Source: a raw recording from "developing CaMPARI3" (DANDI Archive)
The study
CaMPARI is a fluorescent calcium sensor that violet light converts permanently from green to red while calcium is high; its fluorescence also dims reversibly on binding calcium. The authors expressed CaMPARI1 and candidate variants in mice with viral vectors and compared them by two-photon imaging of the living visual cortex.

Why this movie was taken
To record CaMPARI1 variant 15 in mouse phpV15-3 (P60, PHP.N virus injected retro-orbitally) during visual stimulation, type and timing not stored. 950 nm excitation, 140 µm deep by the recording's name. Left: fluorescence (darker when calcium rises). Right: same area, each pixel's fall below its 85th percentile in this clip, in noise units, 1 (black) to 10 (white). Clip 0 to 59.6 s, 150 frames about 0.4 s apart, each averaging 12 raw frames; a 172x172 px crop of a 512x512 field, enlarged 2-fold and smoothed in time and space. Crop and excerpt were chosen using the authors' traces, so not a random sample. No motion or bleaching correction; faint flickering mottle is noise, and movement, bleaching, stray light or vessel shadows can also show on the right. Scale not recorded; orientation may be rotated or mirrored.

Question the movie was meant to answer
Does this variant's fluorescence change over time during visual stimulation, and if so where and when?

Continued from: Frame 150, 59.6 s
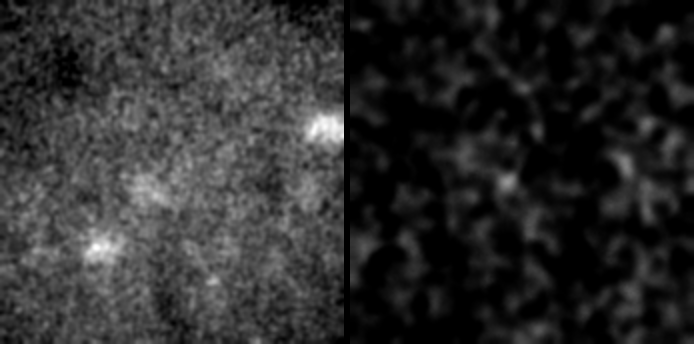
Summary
Visual cortex neurons admit calcium when they fire. Calcium binding dims CaMPARI1 variant 15, and clearance lets it brighten, so a burst should darken a soma and then let it recover. Four labelled somata lie in sensor-filled neuropil. They keep their positions to within a fraction of a pixel, and their outlines vary no more than the image grain allows.

The clearest event is in the lower-left neuron. Its whole soma fades from about 14.8 s, is about 19% below its bright level at 16.4 s and is back by 18.0 s. The neuropil around it loses about 15% and the field about 7%. Weaker dips recur there at 28.8 and 50.4 s. The fainter right-hand soma falls about 21% at 52.4 s and recovers by 54.4 s, but part of that is shared and the rest is near the noise.

The whole field also dims and recovers together, by up to about 10%, notably at 10.4, 26.8, 50.4 and 52.4 s and at the end. It regains its opening brightness near 46.8 s, so bleaching is not the main cause.

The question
Yes, fluorescence changes over time, but the movie does not tie the change to the visual stimulus. One neuron, the lower-left, shows a whole-soma, reversible dimming of about 3 s with a stable outline at 16.4 s, as a calcium response of this variant should look. The surrounding neuropil dims too, so shading by blood above the region, or slight defocus, remains possible. The fainter right-hand neuron at 52.4 s is a second, weaker candidate. The central and brightest somata show nothing clearly beyond the field and noise. A shift of the brain in depth is not seen, although a small loss of focus could escape detection. Without stimulus times, a response to vision is neither demonstrated nor excluded.

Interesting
1. The field-wide dips scale with local brightness and take about a second to develop. Coherent neuropil calcium is one explanation, since in mouse V1 neuropil signals are shared over at least 200 µm (PMC5519560). Blood absorption is another, since calcium-insensitive GFP in V1 also dims during gratings (PMC12119086). Laser power is a third. Confidence in the dips is high, in their cause low. Stimulus times, a co-expressed reference protein and a laser-power record would separate these.

2. The lower-left neuron and its neuropil dim at 16.4 s and, more weakly, at 28.8 and 50.4 s. A cell and local processes with a shared input could do this, and so could a vessel above that widens repeatedly. Other recordings of this variant also show cell-sized patches that dim for one to several seconds, including at another depth in this mouse. I am fairly confident of the first event, less of the repeats. A plasma dye and repeated identical stimuli would test it.

3. The four somata keep unequal brightness throughout. This probably reflects viral dose or focal depth, but tonically higher calcium could keep the fainter cells dim and hide further responses. Confidence in the cause is low. A co-expressed reference protein, z-stacks and silencing activity would test it: a tonically active cell should brighten when silenced.

